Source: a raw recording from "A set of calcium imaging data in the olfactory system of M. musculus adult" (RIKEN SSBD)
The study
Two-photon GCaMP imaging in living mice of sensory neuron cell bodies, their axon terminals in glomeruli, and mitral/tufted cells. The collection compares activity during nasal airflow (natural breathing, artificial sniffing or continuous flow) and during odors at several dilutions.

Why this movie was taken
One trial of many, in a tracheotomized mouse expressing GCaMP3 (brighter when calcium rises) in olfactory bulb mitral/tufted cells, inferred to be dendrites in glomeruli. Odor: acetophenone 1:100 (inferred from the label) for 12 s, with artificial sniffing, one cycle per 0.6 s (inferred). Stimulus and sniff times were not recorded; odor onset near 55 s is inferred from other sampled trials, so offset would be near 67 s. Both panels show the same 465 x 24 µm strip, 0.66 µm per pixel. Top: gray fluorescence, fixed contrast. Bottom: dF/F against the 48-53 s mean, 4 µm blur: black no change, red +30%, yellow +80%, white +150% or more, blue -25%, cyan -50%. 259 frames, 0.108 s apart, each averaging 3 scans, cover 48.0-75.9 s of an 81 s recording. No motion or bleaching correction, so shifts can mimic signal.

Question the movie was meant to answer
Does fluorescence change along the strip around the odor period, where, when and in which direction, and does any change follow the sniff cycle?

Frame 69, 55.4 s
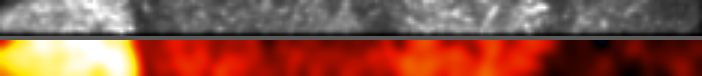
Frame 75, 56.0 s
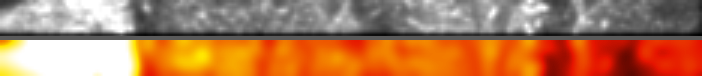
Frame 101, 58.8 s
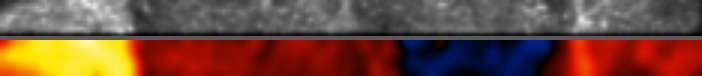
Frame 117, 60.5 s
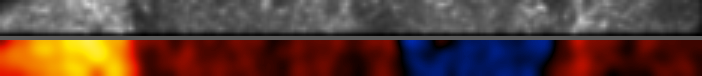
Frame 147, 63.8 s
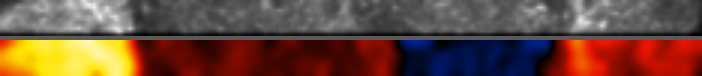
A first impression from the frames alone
The glomerulus with the clearest airflow rhythm flips from odor excitation to suppression and nearly loses that rhythm. Seen: tufts rise to about 70-95% above baseline at 55.6-55.7 s, give a smaller volley at 56.2 s, reach zero by 57.2 s, then stay about 4-10% below baseline through the odor. The sniff-timed swing falls from about 4% to 1% either way and recovers only after about 71 s. The edges are sharp and both neighbours stay positive. Known: many sensory neurons respond to airflow, and periglomerular and short-axon cells can inhibit tufts or sensory terminals. Inference: odor may turn a mechanical sniff signal into near silence, through postsynaptic inhibition, presynaptic inhibition or sensory adaptation. Early excitation followed by loss of background drive is more specific than a plain inhibitory response.

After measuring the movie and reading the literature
Smell briefly excites, then quiets, one breath-driven glomerulus
In the smell centre of a mouse's brain, one cluster of nerve endings that pulses with each artificial sniff of air is strongly excited for the first few sniffs of a smell, then falls below its resting level with a weaker but still visible pulse until about four seconds after the smell ends, in all four repeats of one condition.

A glomerulus is a ball of neuropil where sensory axons carrying one receptor meet mitral/tufted dendrites. Before odor, glomerulus D has the strip's clearest pulse to artificial sniffs (amplitude 0.049, null 0.011), in 4 of 4 trials.

When acetophenone arrives D flashes to about +119%, gives a second volley of +73%, and crosses rest at 57.2 s. It averages -9% through the odor and -12% just after, and is back near 71.7 s. All three other trials opened do the same, at -11 to -17% during odor. No other glomerular region goes below baseline during odor. All four trials are one field, odor and dilution: one glomerulus. There is no blank, dilution or sensory-axon control.

The rhythm is weakened, not nearly lost. Raw amplitude falls to 16-46%, but two neighbours pulse at almost the opposite phase during odor, and their haze partly cancels D's pulse. Bright tufts minus dim pixels inside D, which cancels smooth haze, retain 41-71%, above null in 4 of 4. The same measure finds region E's odor rhythm in 4 of 4 and little in C. D's rhythm is larger in the second half of odor than in the first, in 4 of 4.

The cause is untested. Suppression outlasts the odor by about 4 s, with D still down 11-21% at 68.4-70.2 s when the strongest neighbour is back below baseline; this leans toward lost excitatory input rather than ongoing inhibition from that neighbour. But my quantitative test went against a simple version: lost sniff drive predicts a haze-free fall of 5-16%, and 22-33% is seen. Tonic drive must fall too, or inhibition must act. Raw rhythm and mean recover together (r 0.91-0.99), but haze-free r is 0.33-0.95, and in two trials the rhythm may return before the mean. Glomerulus B stays active and could sustain inhibition. GCaMP3's weak response at low calcium may also shrink the rhythm.

Processing could not easily make the flip: it is in the gray panel before any division by baseline. Averaging three scans to 0.108 s blunts a 0.6 s rhythm equally in all periods. The light smoothing and the thin strip do mix in neighbour light, the artefact behind the near-loss. Starting at 48 s and ending at 75.9 s hides slower drifts and the end of the rebound.

The record has no paper text and the likely source was unavailable, so plotting in Figure 5 or S5 is unknown. The nearest paper opened, PMC8059884, already reports biphasic glomerular responses and suppressed output with reduced glutamate. What remains is a repeatable example in one glomerulus with its clean-air rhythm followed throughout.

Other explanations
1. Postsynaptic inhibition (lateral or within the glomerulus), about 35%. For: the mean falls more than lost sniff drive predicts in 4 of 4; neighbours are active during odor; B stays active afterward. Against: A and E, the strongest odor-phase neighbours, have ended while D is still suppressed; in another study suppressed mitral/tufted calcium nearly always came with reduced glutamate input (PMC8059884).
2. Presynaptic inhibition of sensory terminals, about 15%. Predicts odor and airflow drive falling together, as seen; not separable here from adaptation.
3. A mix or another cause, including loss of tonic or centrifugal drive, about 20%.
4. Indicator threshold as a contributor to the weaker rhythm: GCaMP3 responds weakly at low calcium, so a lower mean alone would shrink the rhythm. Not excluded. Rhythm near or at its pre-odor size with contrast still low in 2 of 4 trials argues mildly against it as sole cause (noisy windows).
5. Neighbour haze for the apparent near-silence: largely true. It adds light in odor, so it cannot make the dip.
6. Motion, bleaching, detector offset alone: under 3% for the dip. Slow axial drift is not directly measurable, but sharp glomerular edges and repetition in 4 of 4 argue against it.

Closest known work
Nearest opened: PMC8059884 (passages). Glutamate onto mitral/tufted dendrites: biphasic excitation and suppression in 3.5% (26/748) of glomerulus-odor pairs, stronger adaptation at higher concentration, suppressed calcium usually with reduced glutamate, sensory adaptation named as a possible cause. Same: response type and candidate mechanism. Left as new, at most: following the clean-air rhythm of one glomerulus through the switch and back; the passages read do not describe that.
PMC8474650 (opened): 18 of 500 output glomeruli change from a rise to suppression across odor pulses; output adapts more than input. No clean-air rhythm in the passages read.
PMC11908152 (opened): output suppressed or non-monotonic with concentration, explained by inhibition.
PMC6597857 (opened): suppression linked to odor or clean-air inhalation in cell bodies.
PMC7378796 (opened): sniff-locking of sensory and output neurons.
PMC13116878 (opened): basal glomerular activity depends on airflow.
PMC4585128 (opened, only a methods passage returned; abstract): habituation attributed to reduced peripheral input.
Lecoq 2009, PMC6666444: not in the open collection; known by title and citations only.

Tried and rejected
'Nearly loses the rhythm': rejected as worded, 0 of 4 after haze removal (41-71% remains). 'Lost sniff drive accounts for most of the dip': my own earlier reading, rejected because haze-free predictions fall short in 4 of 4. 'Rhythm and mean recover tightly together': held for raw signal only; haze-free r is 0.33-0.95. 'Only after about 71 s': not confirmed. Phase shift of the remaining rhythm: raw -42 to -79 degrees, haze-free -10 to -42 degrees; a small consistent advance in 4 of 4, not claimed because incomplete haze removal could produce it. Detector offset as cause of rhythm loss: rejected, absolute amplitudes fall. Motion, bleaching, repeated frames: rejected. Full 100% gap subtraction (ratio up to 0.39-0.89) kept only as an upper bound, since gaps contain odor-excited processes. The 'min t 75.90' printed in a check is a smoothing edge error and was not used.

